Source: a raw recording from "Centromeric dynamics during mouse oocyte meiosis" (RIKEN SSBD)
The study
Confocal time-lapses of mouse oocytes in meiosis, concerning SUMO, PIAS ligases (SUMO E3 enzymes), Sgo2 (shugoshin 2, known as a protector of centromeric cohesion) and the phosphatase PP2A at centromeres, and centromeric cohesion.

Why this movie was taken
It is one of several recordings of Sgo2-/- oocytes expressing mNeonGreen-PIAS1-CENP-C, in which CENP-C targets PIAS1 to kinetochores; the collection also has Sgo2+/+ oocytes with mNeonGreen-CENP-C. The exact comparison intended is not stated. Left: fluorescence, a maximum projection of 21 planes 1.2 µm apart; green is the fusion, magenta is not named but probably H2B-mCherry (chromosomes). Right: transmitted light, middle plane only. Field 30 µm, 0.068 µm per pixel. 398 frames, about 1.81 min apart, 0 to 717.2 min; 6 are missing and black. The stage at the first frame is not recorded and no treatment time is given. Projection loses depth, objects can leave the field or stack, and whole-field jumps are probably re-centring. Images are smoothed, with gamma 0.8 and fixed contrast; bleaching is uncorrected, so dimming alone is not loss of protein. It was not chosen for its content and may be uneventful.

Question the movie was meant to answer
In an oocyte lacking Sgo2 and expressing kinetochore-targeted PIAS1, how do the kinetochore signals and chromosomes move and change in arrangement over time?

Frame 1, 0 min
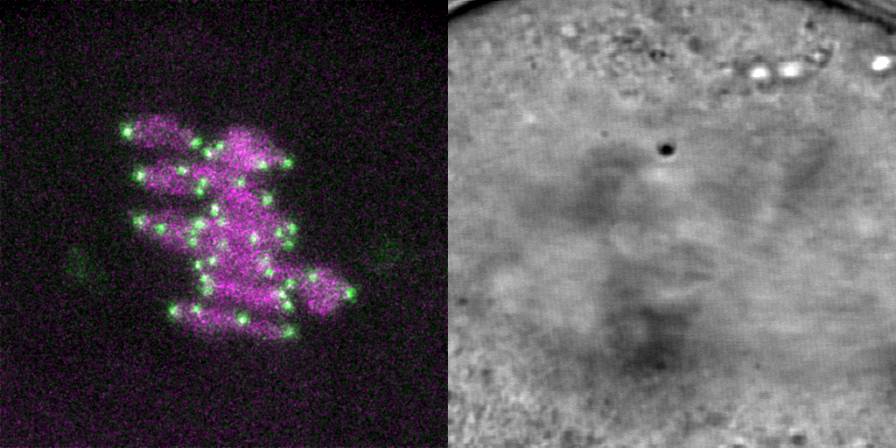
The system is the meiotic spindle of a mouse oocyte and the chromosomes it is pulling. In meiosis I, homologous chromosomes stay joined as bivalents, 20 in mouse, through crossovers and cohesin on the arms. The two sister kinetochores of each homologue normally act as one unit, so the pair is pulled to one pole. Separase later cuts arm cohesin, while Sgo2 and PP2A normally shield centromeric cohesin so that sisters stay paired until meiosis II. This oocyte lacks Sgo2 and carries PIAS1, a SUMO ligase, tethered to kinetochores through CENP-C. The recording can show how kinetochores and chromosomes move under those conditions, but not SUMOylation or cohesin themselves.

The oocyte now looks to be in late prometaphase or metaphase I. The chromosomes form a loose plate, and several long bodies, probably bivalents under tension, lie across it with PIAS1-CENP-C foci at opposite ends. Congression is incomplete, or the plate is fluctuating: several chromosomes jut toward one pole and another toward the opposite pole. Many foci look single, as expected for paired sisters, though some lie close together; overlap in the projection prevents a reliable count. Faint diffuse patches flank the plate, probably fusion protein at the spindle poles. No segregation is visible yet.

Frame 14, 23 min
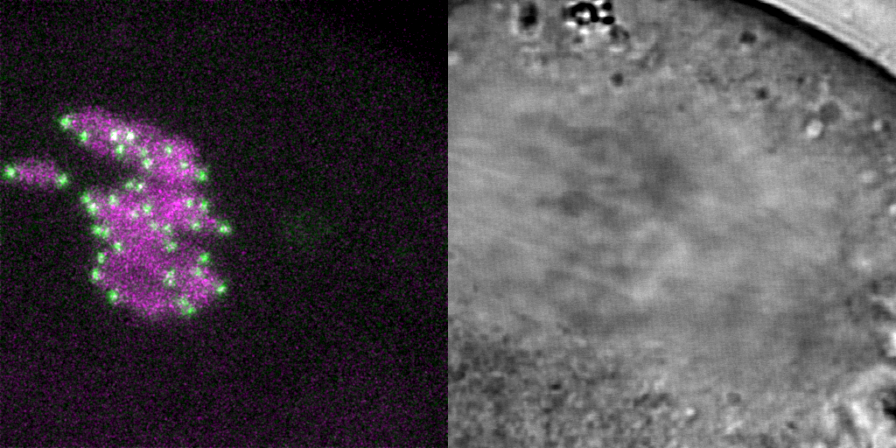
The bivalents are still being pulled back and forth on a spindle that has not entered anaphase. One that jutted toward one pole at the start had rejoined the plate within about 7 min, while others moved out on both sides. The excursions are unsynchronised, so kinetochore-microtubule forces are acting on each pair separately.

The largest comes last: a bivalent still attached to the plate's edge at 20 min lies clear of it by 22 to 23 min, if, as seems likely, it is the same one. Measured from the opposite probable pole, to discount re-centring, it advances only about 1.5 µm and its leading kinetochore stops roughly 4 µm short of the nearer pole; the plate's rearrangement behind it helps open the gap. Its PIAS1-CENP-C foci remain at opposite ends of one chromatin body, so the homologues look still joined; unbalanced or incorrect attachment would explain this better than segregation. In other work, Sgo2 promotes congression and bi-orientation, and recruits the microtubule depolymerase MCAK, which limits bivalent stretching [PMC3816256]. These roles may matter here, but one oocyte cannot show that.

The probable poles stayed about 20 to 22 µm apart while both were visible, arguing against anaphase elongation.

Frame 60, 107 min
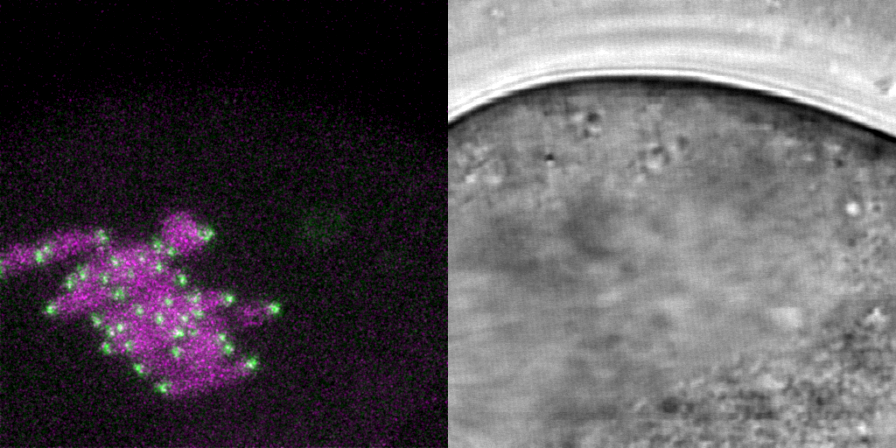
The oocyte remains in prometaphase or metaphase I 107 min into the recording, still failing to hold every bivalent on the plate. By 38 min the escaped bivalent is no longer apart, so it probably rejoined the others. At 65 min pairs jut from the plate's edges toward both poles. From about 74 min one pair lies free near the same pole as before in most frames, though it cannot be identified as the same pair. At 76 min a second pair is also free on the opposite side, but it is back at the plate by 78 min, so not every escape lasts.

The stray pairs' PIAS1-CENP-C foci are only about 3.5 to 4 µm apart, against roughly 6 to 7 µm in some plate bivalents. Tilt could shorten them, but strong pull from one pole with little opposing force fits too. Both ends remain joined by chromatin, so homologues still appear connected.

The probable poles separate from about 23 to 26 µm between 38 and 79 min, and one comes closer to the cortex (roughly 13 to 8 µm by 107 min). This could be spindle lengthening and migration, or a change in tilt; without homologue separation, it is not anaphase.

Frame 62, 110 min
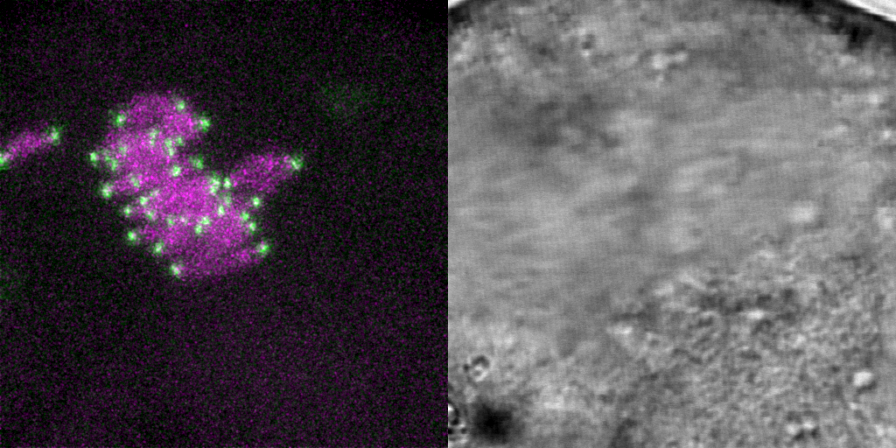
Bivalents at one edge of the plate pull back into alignment while one pair stays stranded, so congression still works for most but not all. At 107 min the stray pair sat end to end with a neighbour jutting from the plate; by 110 min about 3 µm separates its inner kinetochores from the plate. Measured against the probable opposite pole, to discount the field re-centring, the stray has hardly moved. The gap opened mainly because the neighbour slid back, by roughly 2 to 4 µm in 3.6 min depending on which focus is its own. A rounded bivalent on the other face drew in too, while another still juts that way.

The stray's PIAS1-CENP-C foci still cap one chromatin body, so its homologues look joined. One explanation is that the neighbour regained balanced pull from both poles while the stray remains attached mainly to one; attachments are not visible. The probable poles remain about 26 µm apart, so this is still not anaphase.

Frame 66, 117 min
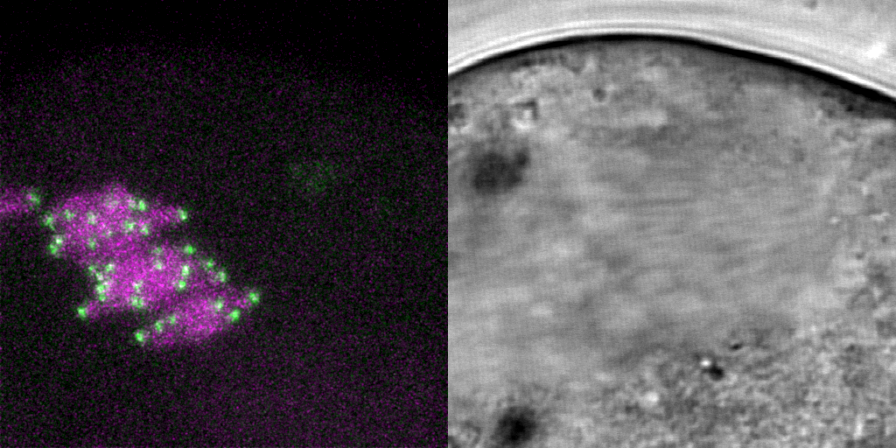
The bivalent still jutting toward the visible probable pole is drawn back, while the stray pair stays stranded on the opposite side. The jutting pair barely moves until 112 min, then its outer PIAS1-CENP-C focus retreats about 1.5 µm from that pole by 114 min, and by 116 min it can no longer be singled out. This fits renewed pull from the far pole, though attachments are not visible. The stray's gap varies between about 1.5 and 3.5 µm, narrowest at 117 min; this single-frame change is not clear evidence of rejoining.

The plate also opens into three bundles, clearest at 116 min. The clefts run roughly along the spindle axis, and each bundle retains foci toward both poles, so bivalents are spreading sideways or being revealed by a change in tilt, rather than homologues separating. The bundles now look staggered along the axis, suggesting a less orderly plate, although rotation could contribute. The second pole is out of view, so spindle length cannot be checked, but nothing indicates anaphase.

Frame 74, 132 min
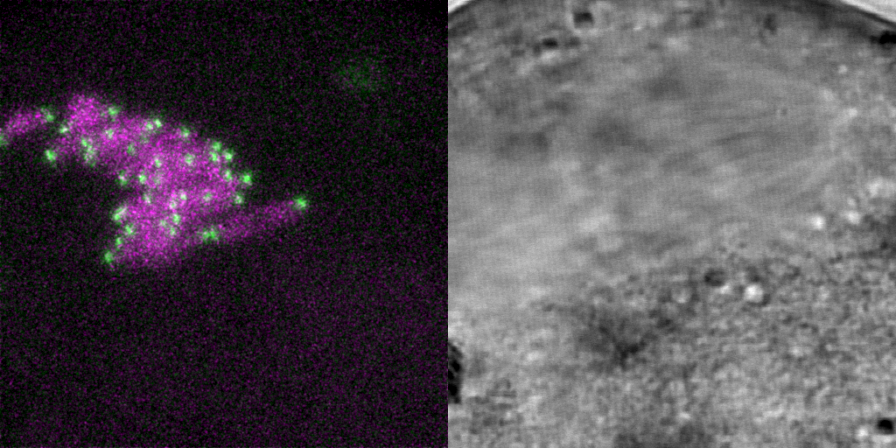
One bivalent at the plate's edge is now pulled toward the visible probable pole, on the opposite side from the stranded pair. It begins to protrude by about 126 min, then slides roughly 2 to 4 µm relative to the plate between 130 and 132 min, leaving most of its length outside. Its single leading PIAS1-CENP-C focus and a close trailing doublet lie about 6.5 µm apart, with thin chromatin between them. Its span probably barely changes during the slide, so the whole bivalent seems to be moving under opposing pull, with homologues still joined. The doublet could be slightly parted sister kinetochores or a neighbour's focus overlapping in projection.

The stranded pair still has a span of about 3.5 µm and a fluctuating gap from the plate, so it has not clearly rejoined. The clefts between bundles largely close by 126 min, so that splitting was reversible rearrangement or tilt. Alignment remains unstable, but nothing here indicates anaphase.

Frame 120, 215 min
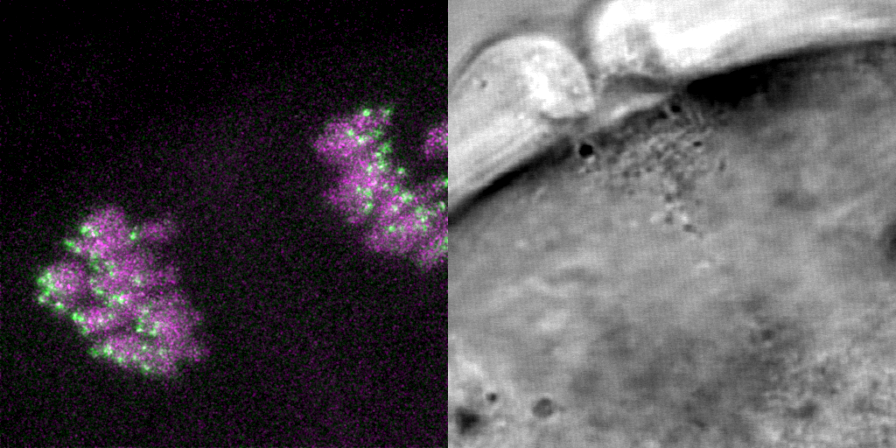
The oocyte has entered anaphase I. The single chromosome mass at 206 min begins to lengthen at 208 min, then becomes two sets about 8 µm apart at 210 min, 13 µm at 211 min and roughly 19 µm at 215 min, when the farther set is partly out of view. PIAS1-CENP-C foci lie mainly on the poleward sides and chromatin trails, as expected when kinetochores are pulled after arm cohesion is cut, presumably by separase. At 211 min one chromosome runs ahead of each set, so not all travel in step.

Alignment improved first. The stranded pair was still free at 159 min but no longer apart by 164 min. The probable poles had moved from about 26 µm apart to about 30 µm by 148 to 150 min, well before anaphase, through spindle lengthening or reduced tilt. By 201 min the bivalents formed compact bundles with foci on both pole-facing sides. Better two-sided attachment may have satisfied the checkpoint, but the order alone does not prove it. No chromatin bridge is visible.

Resolvable foci rise from about 37 to about 60 as the sets part. Sister kinetochores resolving and reduced overlap could both contribute, and an Sgo2+/+ oocyte shows a similar rise, so this does not reveal lost cohesion. In other work, sisters without Sgo2 still go to one pole but fall apart in anaphase I [PMC5612927].

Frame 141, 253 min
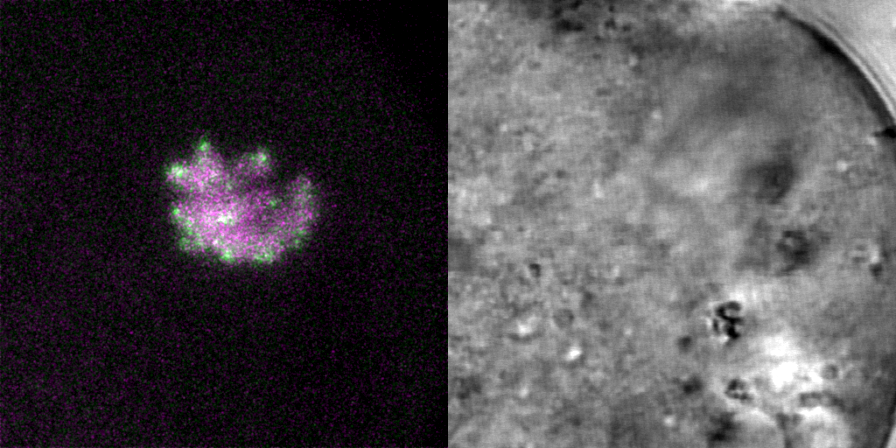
The oocyte finishes pulling the homologues apart and enters telophase I. Between 215 and 219 min the gap between the two sets widens by roughly 5 µm, then changes little until the other set leaves view after 222 min. A line of granules extending inward from the cortex between the sets grows from roughly 9 to 16 µm over 215 to 219 min, and the cell surface is notched close to it by 222 min. It probably marks an ingressing cleavage furrow, but neither its closure nor a polar body is seen. Clear, rounded bulges outside the nearby cortex at 215 to 217 min could be blebs raised as the cortex contracts, though their identity is uncertain.

The set still in view is led by its PIAS1-CENP-C foci, with chromatin arms trailing as separate fingers at 228 min. From 235 min the same set, followed through a shift of the field, looks compact and rounded; granular cytoplasm around it suggests it stays in the egg. By 246 to 253 min it forms an open crescent with many foci on its outer rim, perhaps chromosomes gathered around a shrinking spindle end, though rotation toward the viewer could contribute.

Short chromosome projections remain, so the chromatin has not formed a smooth nucleus. Crowded foci still cannot show whether sisters have separated without Sgo2.

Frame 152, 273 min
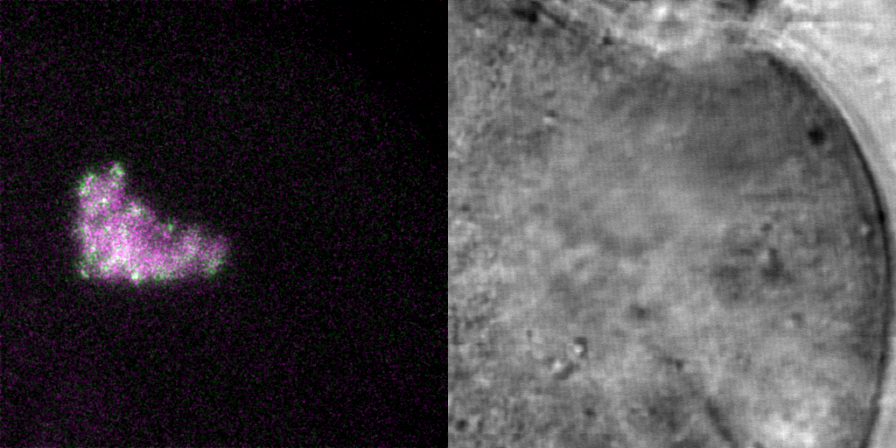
The chromosome set is slowly rearranging as one condensed group, probably in the transition from telophase I to meiosis II. Mouse oocytes normally skip interphase here and build a new spindle around chromosomes that stay condensed. That fits what is seen: the chromatin keeps its knobbly outline, with no smooth nucleus forming.

The crescent opens gradually. Its far arm swings outward, the neighbouring projection merges into the mass by about 264 min, and by 273 min the set is an L roughly 10 µm across. Rotation of a curved sheet could give the same outline, so this need not mean that individual chromosomes moved far. PIAS1-CENP-C foci still dot the outer rim, but several also lie along the inner edge. This is compatible with weakening of the one-sided poleward pull of anaphase, though tilt could also expose them.

No plate or two-sided alignment has formed, so a working meiosis II spindle is not evident. The crowded foci still do not show whether sisters have separated.

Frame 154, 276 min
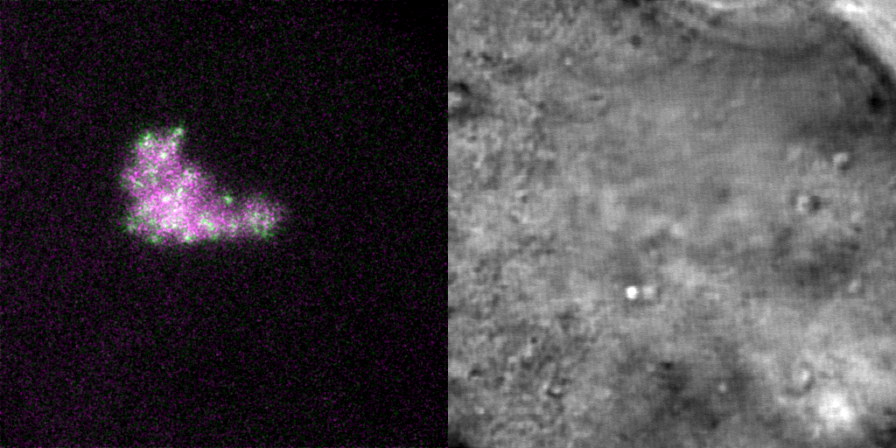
The chromosomes are still condensed and clustered, and only the far end of the long arm changes noticeably. By 276 min its tip is a rounded knob about 3 µm across, carrying several PIAS1-CENP-C foci and joined to the rest by a thinner chromatin neck. The arm was already tapering at 275 min, and the set's width grew only from about 10 to 11 µm. A small group of chromosomes may be loosening from its neighbours, perhaps as microtubules reorganise for meiosis II, but slight rotation could reveal the same gap, and the neck appears clearly in just one frame.

The single focus on the inner edge now stands clearer of chromatin. It could be a kinetochore at the tip of a thinly labelled chromosome, so it does not show a separated chromatid. The whole set's shift is matched by cytoplasmic landmarks, so it is mostly re-centring rather than chromosome transport. No plate has formed.

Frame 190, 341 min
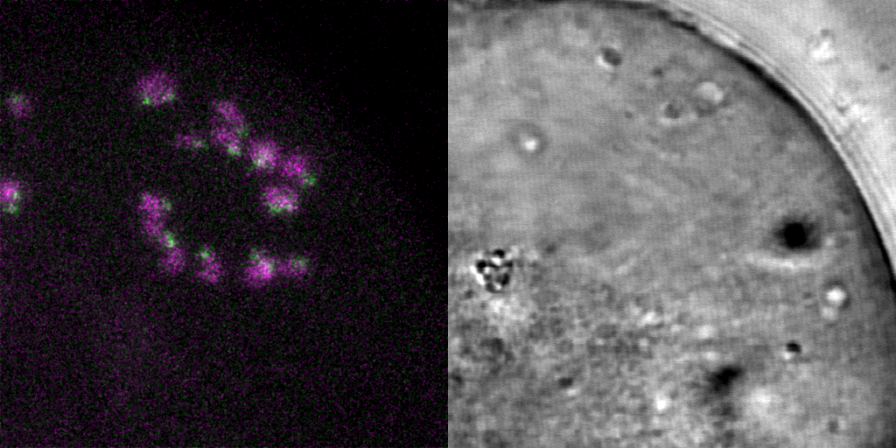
The condensed set now breaks up into individual chromosomes, probably because meiosis II microtubules are pulling on chromatin that sister cohesion no longer holds in pairs. The thin-necked knob was an early sign: it persists until the first body detaches from it at about 289 min, another leaves the opposite side by 294 min, and several are free by 298 min. Dispersal is fastest from 298 to 309 min, when they spread across almost 30 µm. They remain scattered afterwards, some leaving view, and at 341 min those in view form an open ring without a plate.

Many bodies are short rods with PIAS1-CENP-C at one end, as expected for single telocentric chromatids. About 30 chromatin peaks can be separated at 307 to 311 min, above the 20 sister pairs expected in a normal set, though overlap makes this tentative. In other work, Sgo2-deficient oocytes enter meiosis II with sisters already apart and cannot build tension-bearing attachments [PMC5612927]. Unaligned intact pairs remain possible for some.

A granular body presses into the cortex from outside at 311 to 323 min, and chromosome label appears at its position from about 320 min, so it is probably the first polar body.

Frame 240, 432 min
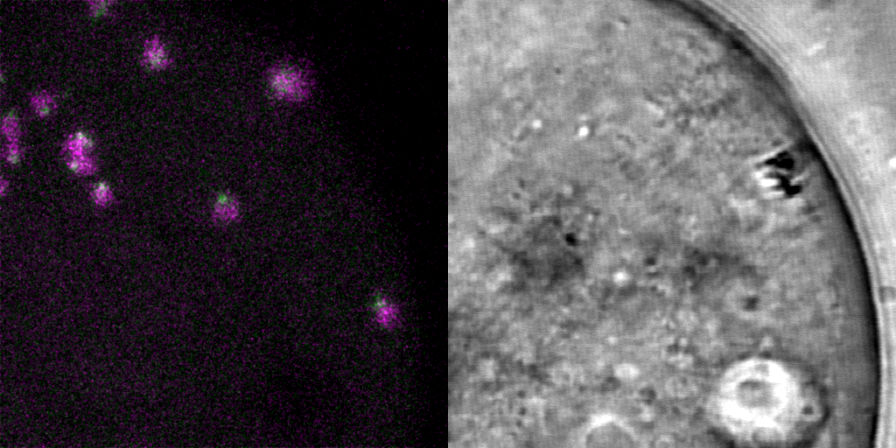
The scattered chromosomes remain condensed but never align, suggesting that the oocyte stays in a meiosis II-like state without a spindle that can gather them. The ring seen at 341 min proves transient. By 372 min many bodies lie in two loose groups about 10 µm apart, possibly chromatids drawn toward opposite poles, but by 401 min they are strung out again and no lasting plate or anaphase follows.

Isolation increases. At 432 min one body lies about 3 µm from the cortex and roughly 13 µm from its nearest visible neighbour, hard to fit within one compact spindle. Detached chromatids could be pushed by weakly organised microtubules or carried by cytoplasmic flow. Near-empty views at 417 min reflect a field shift, shown by the moving vacuole, not chromosome loss.

Most bodies still carry one PIAS1-CENP-C focus or a tight cluster, consistent with single chromatids. One larger body has foci at both ends, so a surviving sister pair or two overlapping chromatids remains possible.

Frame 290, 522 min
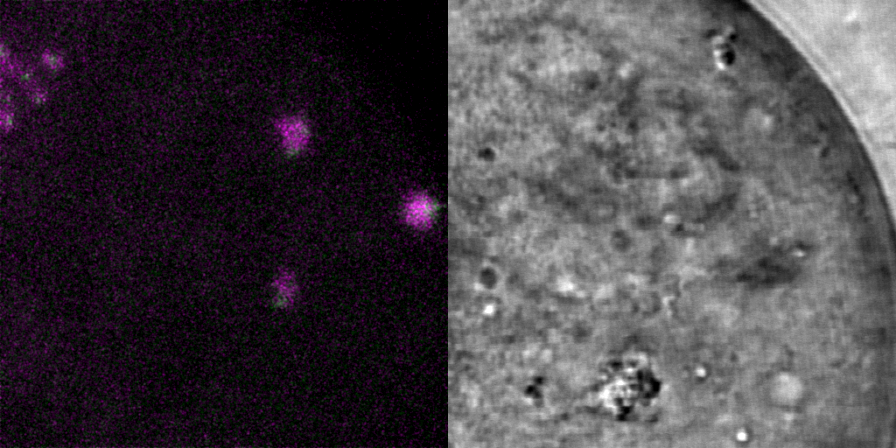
The chromosomes stay condensed and scattered, still without a plate or second anaphase, so the oocyte probably remains in a meiosis II-like state. A larger rounded body, about 2.5 to 3 µm across, stays within roughly 0.5 to 3 µm of the cortex in projection, suggesting that it is retained there. It could be several chromatids stuck together.

Others keep shifting relative to it. From 477 to 491 min a neighbouring pair drifts, its nearer member going from about 11 to 14 µm away, while the two stay roughly 10 µm apart. Cytoplasmic flow or a shared microtubule array could carry both. Between 491 and 500 min, however, the spacing of the bodies in that place falls to about 5 µm. They are therefore not held in one rigid arrangement; uneven flow or separate pulling fits better.

At 446 min two neighbouring bodies have PIAS1-CENP-C foci facing each other; microtubules between them could orient kinetochores this way, but so could chance. A group reappearing at 522 min shows that the sparse earlier views do not mean wholesale chromosome loss. PIAS1-CENP-C foci look weaker, which bleaching or depth could explain.

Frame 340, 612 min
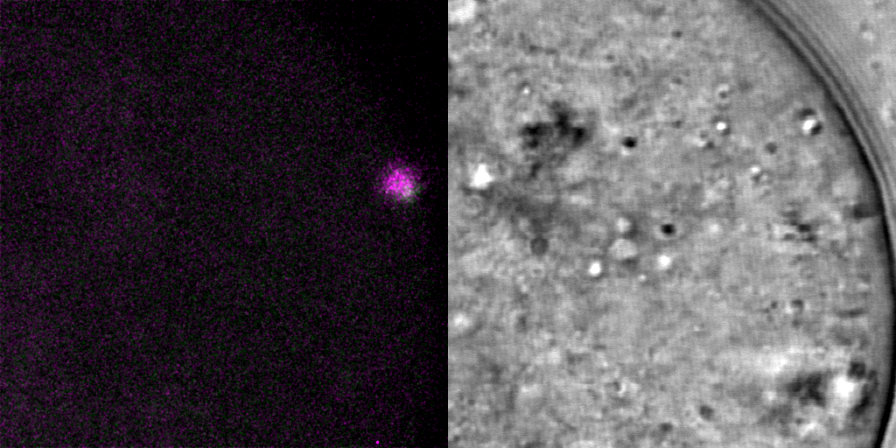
The larger chromatin body stays held beneath the cortex, compact and condensed, while other chromosomes come and go around it. Its centre remains within roughly 1 to 3.5 µm of the cell edge in projection, although the granules around it rearrange between frames, so simple drift seems less likely than retention in the cortical layer. In other mouse eggs, chromatin near the cortex builds an actin cap through Ran-GTP, which could help hold it here, but actin is unlabelled and the adjacent cortex shows no bulge.

PIAS1-CENP-C still marks this body, so some kinetochore-bound fusion persists. The signal lies mainly on the cortex-facing side until about 591 min, then along the flank from 593 to 609 min and obliquely outward at 612 min, so the body turns while it stays near the edge. It could be one chromatid or several clumped together.

Single bodies appear about 10 to 12 µm away at 537, 553, 598 and 609 min, so its solitude at 612 min probably reflects others outside the imaged volume rather than chromosome loss. No plate, second anaphase or expanding nucleus is visible, consistent with a continuing meiosis II-like state.

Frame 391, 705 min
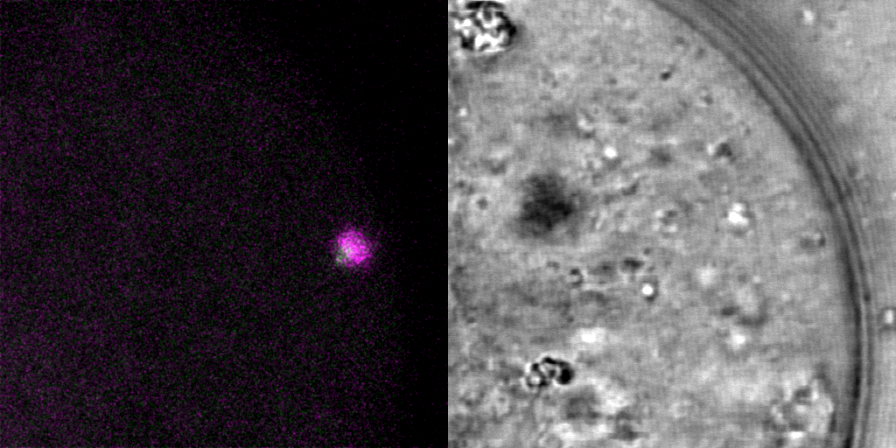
The larger chromatin body stays near the cortex, condensed and about 2.5 to 3 µm across, but it now turns round. PIAS1-CENP-C faces the cell edge at 629 min, lies obliquely and more centrally at 643 min, swings past the flank between about 647 and 652 min, and remains mostly on the inward side to 705 min. Microtubules reaching in from the cytoplasm could have pulled the kinetochore end round and held it, or a loosely held body may simply have rotated.

If it is tethered, its hold on the cortex is probably through chromatin or surrounding cytoskeleton rather than the kinetochore. The gap to the edge varies from about 1.5 to 4 µm, ending near 3 to 4 µm, so firm cortical attachment now looks less certain.

A second chromatin body about 5 µm from the edge keeps roughly 10 to 11 µm from the first at 618 to 634 min, then is lost from view. Their steady spacing suggests that the outer cytoplasm holds both, not just one. More chromatin enters view about 26 µm away at 674 min, so other chromosomes persist, widely dispersed. No plate, second anaphase or nucleus is visible, so the meiosis II-like state probably continues.

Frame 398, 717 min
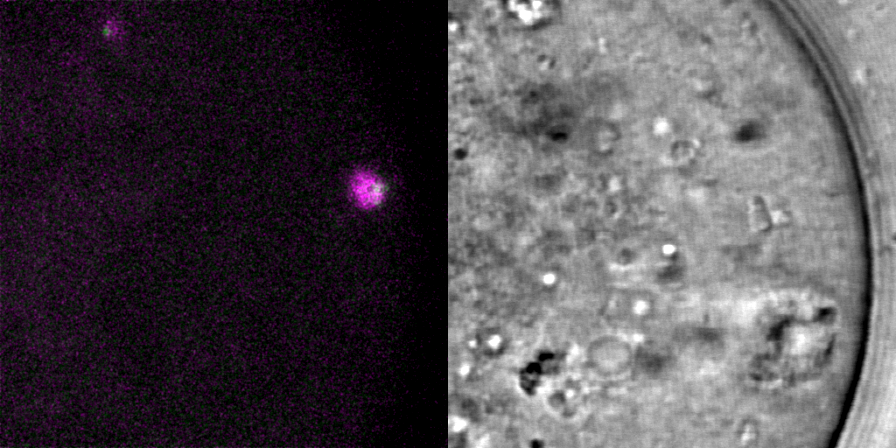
The larger chromatin body remains condensed under the cortex and turns again, this time back to its earlier orientation. PIAS1-CENP-C sits on its inward side until 708 min, passes along its flank at 712 to 714 min and faces the cell edge at 715 to 717 min. Reversal within about 9 min weakens my idea of sustained microtubule pull on the kinetochore; a loosely held body turning in moving cytoplasm fits better, though intermittent pulling remains possible.

The body's position is steadier than its orientation. Its centre stays roughly 3 µm from the edge and about 10 to 11 µm from a large granular inclusion beneath the same cortex, while small granules rearrange. The cortical cytoplasm probably retains both.

Small chromatin bodies persist about 20 µm away, one with a PIAS1-CENP-C focus at 717 min. The recording therefore ends with condensed, dispersed chromosomes and no plate, second anaphase or nucleus: a meiosis II-like state that never resolved. One oocyte cannot separate the effects of Sgo2 loss and PIAS1 tethering.

